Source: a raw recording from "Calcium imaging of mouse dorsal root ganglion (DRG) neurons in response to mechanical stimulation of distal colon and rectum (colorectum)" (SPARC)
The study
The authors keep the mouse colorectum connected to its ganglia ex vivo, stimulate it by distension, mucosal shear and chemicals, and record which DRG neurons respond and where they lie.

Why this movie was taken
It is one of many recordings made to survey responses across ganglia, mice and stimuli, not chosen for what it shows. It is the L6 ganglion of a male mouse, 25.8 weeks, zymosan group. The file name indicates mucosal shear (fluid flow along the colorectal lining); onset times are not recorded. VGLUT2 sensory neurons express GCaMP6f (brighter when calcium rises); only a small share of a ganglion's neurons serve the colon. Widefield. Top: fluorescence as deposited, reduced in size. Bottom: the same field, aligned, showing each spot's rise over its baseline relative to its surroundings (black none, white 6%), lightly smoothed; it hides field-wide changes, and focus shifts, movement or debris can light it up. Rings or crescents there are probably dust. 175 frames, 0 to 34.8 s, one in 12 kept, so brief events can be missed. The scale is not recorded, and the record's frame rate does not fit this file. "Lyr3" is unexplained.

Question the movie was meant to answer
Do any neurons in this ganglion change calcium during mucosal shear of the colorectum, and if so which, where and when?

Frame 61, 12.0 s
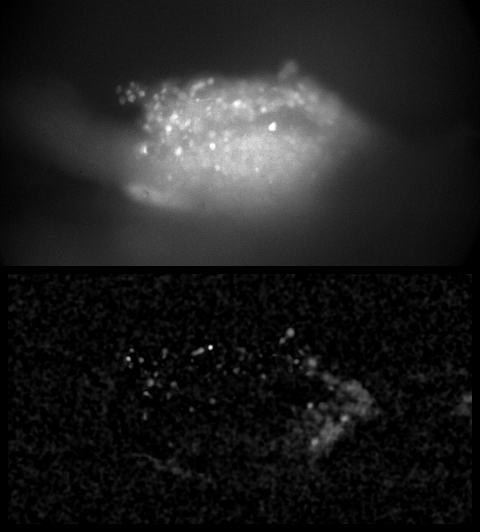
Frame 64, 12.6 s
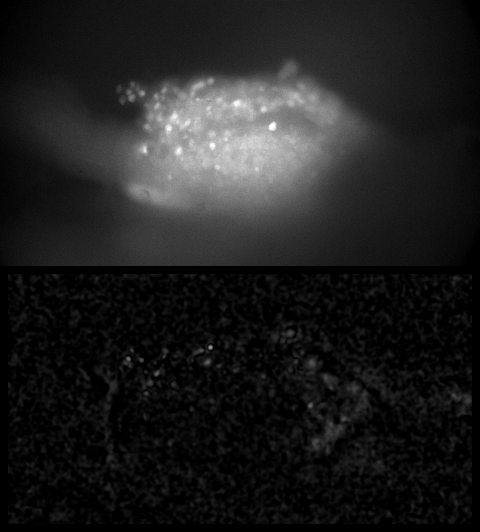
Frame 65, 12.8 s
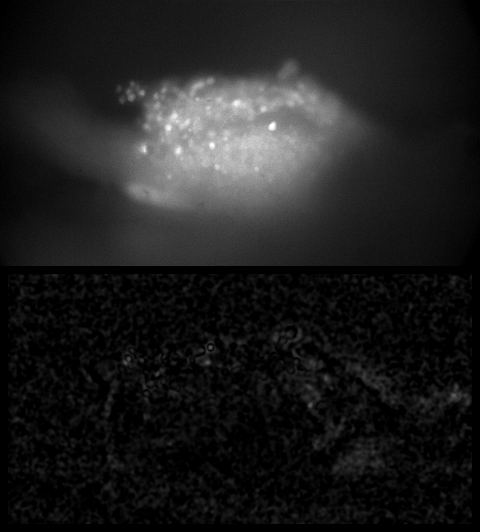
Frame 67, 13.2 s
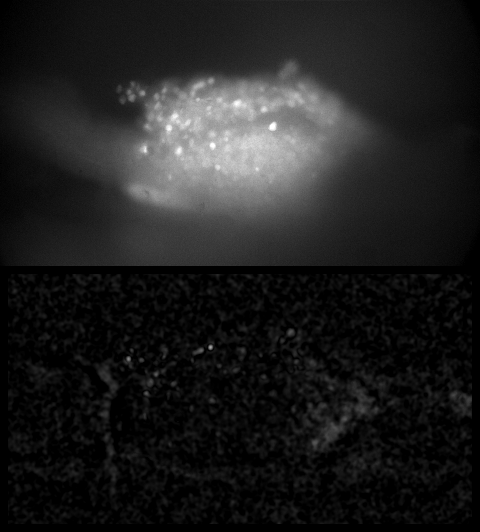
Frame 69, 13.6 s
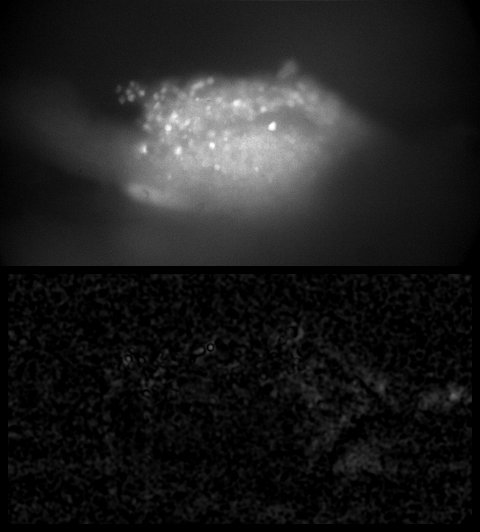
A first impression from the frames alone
One neuron fires repeated calcium bursts that outlast the probable flow period. The same small soma brightens at about 10.0, 12.6, 18.8, 25.0-25.4, 26.8 and 34.6 s, by roughly 4-10% according to the notes, while the bright soma beside it does not follow. The last rise comes when the ganglion is at rest, more than 6 s after the quivering stops, so movement cannot explain it. The cell is silent for the first 9.6 s. From established knowledge, GCaMP6f would report short spike bursts this way. Inference: the cell has ongoing or after-discharge firing, possibly raised by zymosan, or shear starts a firing state that outlasts it. The notes say it also bursts in a distension recording of this ganglion, so it could be a bimodal colorectal afferent or a cell that fires regardless of the stimulus.

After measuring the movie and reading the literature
One neuron fires without a visible trigger
In one mouse ganglion, a single sensory neuron, probably one that serves the colorectum, gives irregular calcium bursts that continue after flushing seems to have ended and also appear in a second recording with no visible sign of a stimulus, although in four other recordings of that ganglion it does not.

What could not be tested comes first. There is no flow or pressure log, no spike or nerve block, and no saline mouse was compared. Where the firing starts, and whether zymosan matters, are unknown.

The observation is confirmed for one neuron. A dim soma near the long margin brightens six times, at 9.8, 12.6, 18.8, 25.4, 26.8 and 34.6 s, by 4-10% against a noise of 0.54%. No other soma-like site of 200 reaches six events, and 1 of 527 grid sites does. Neighbours follow only focus drift, and all six events survive regression on shift, field and neighbour brightness.

Could processing have made them? I used the fluorescence panel, not the display panel. Keeping one frame in 12 can hide or clip events but not create a compact spot lasting several frames. Registration could mislead while the tissue moves, but the 34.6 s event and all eight in Lyr3_2d occur in a still field. Size reduction could merge stacked cells.

The claim that bursts outlast flow rests on 1 of 6 events, about 6 s after the quivering stops at 28.2 s, and it is cut off by the end of the file. The other five lie within the motion period, as chance predicts (P = 0.31). So this movie neither shows nor excludes a shear effect.

The stronger evidence is Lyr3_2d: eight events up to 19.5%, no motion before onsets beyond chance, no other spot detected. It is labelled distension; that distension was absent or ineffective is my inference. Few responders are in good focus there, so their silence is limited evidence.

A spot at the same position in two Lyr1 files responds to the first and, once, the second distension step, and to shear onset, and is otherwise silent. This suggests a colorectal afferent. It does not fit the authors' muscular-mucosal class, which responds at all four pressures. But the local image correlates only 0.34 between planes, so identity rests on centroids, and four of six files show no ongoing bursts.

My reading, about 65% likely, is irregular ongoing firing, in 2 of 6 files of one ganglion, not locked to shear. Calcium transients are seen; spikes are inferred from the authors' calibration. The nearest known result is PMC11017743, spontaneous transients in single ganglion neurons; irregular rectal afferent firing is also published. What remains new is one example in a colorectum-attached ganglion. Practical caution: a transient during stimulation is not necessarily evoked.

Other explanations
1. Small colon contractions or residual pressure drive the cell (about 40%; compatible with the best explanation, which leaves origin open). For: a spot at this place is distension-sensitive. Against: no motion before onsets in Lyr3_2d and no co-active cell found. Sub-visible contractions are not excluded.
2. Shear evokes the events during flow (about 15%). For: 5 of 6 fall in the motion period, none in the 5.6 s before. Against: that share is expected by chance (P = 0.31); 8 similar events in Lyr3_2d.
3. Shear starts an after-discharge (about 10%). For: 1 of 6 events comes 6 s after motion. Against: one event cannot establish it; silence after the onset event in Lyr1_3s.
4. Distension was effective but unseen in Lyr3_2d (about 15%). For: the file is labelled distension, with no log. Against: still field; sites active in Lyr1 are flat. Of those, only 294,112 (local correlation 0.95) and 210,74 (0.89) are well matched in focus; 338,135 (about 0.02) is not visible, so its silence says nothing.
5. Two stacked cells taken as one across planes (about 15%). For: correlation 0.34. Against: centroids within 0.8 pixel. This would remove the colorectal identity but not the bursts.
6. Movement, focus or spill-over (under 3%). Against: checks and the still Lyr3_2d.
7. Zymosan-raised excitability: untested.
The percentages overlap and do not sum to 100.

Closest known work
Nearest: PMC11017743 (opened, passages): spontaneous calcium transients in single L4 DRG neurons, silenced by lidocaine on the nerve; 23.9% of neurons in arthritis vs 7.9% in saline controls, not significant. Same phenomenon; differs in limb nerve, GCaMP6s and in vivo. What is left as new here is only one further example, in a colorectum-attached L6 ganglion.
PMC7991386 (opened): same lab, preparation and indicator; single-spike shear transients; I found only evoked responses.
PMC6513768 (opened, parts): same approach; GCaMP6f transients above 3%, back to baseline in 1-2 s; muscular-mucosal afferents are 18.4% of L6; unevoked firing not found in the parts read.
PMC5298880 (opened, passages): irregular spontaneous firing in 24 of 28 human rectal nerves, with pauses up to 30 s; same organ and pattern; differs in species and multiunit recording.
PMC6990608 (opened, passages): mouse colonic afferents have baseline spontaneous activity (8.3 spikes/s); nerve recording, not single-cell imaging.
PMC3791392 (opened, passages): ongoing calcium transients in spinal afferent endings of stretched mouse colon; endings, not somata.
PMC6288476 (opened, passages): zymosan lowers the share of mechanically silent afferents; no ongoing bursts in the passages read.

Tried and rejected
Movement, focus and spill-over: rejected. Lyr0 and Lyr1 files as simultaneous planes: shift correlations 0.26/0.29 and about 0.06 give no support. The automatic detector in the main movie returned 53 sites; those listed are mostly the 28.2 s refocus jump. The Lyr1_1d peak at 11.4 s is a shoulder on a decaying response and is not counted. My earlier claim that most shear responders are silent in the main movie is narrowed: 294,112 changes by -0.1 to 0.5% (7.1-7.9% in Lyr1_3s), but 210,74 rises 7.2% and 318,100 rises 3.2% mid-movie, and 310,141 rises 2.7% early; focus drift may explain these, but that was not tested. The slow rise at 178,151 after 28 s was not pursued.

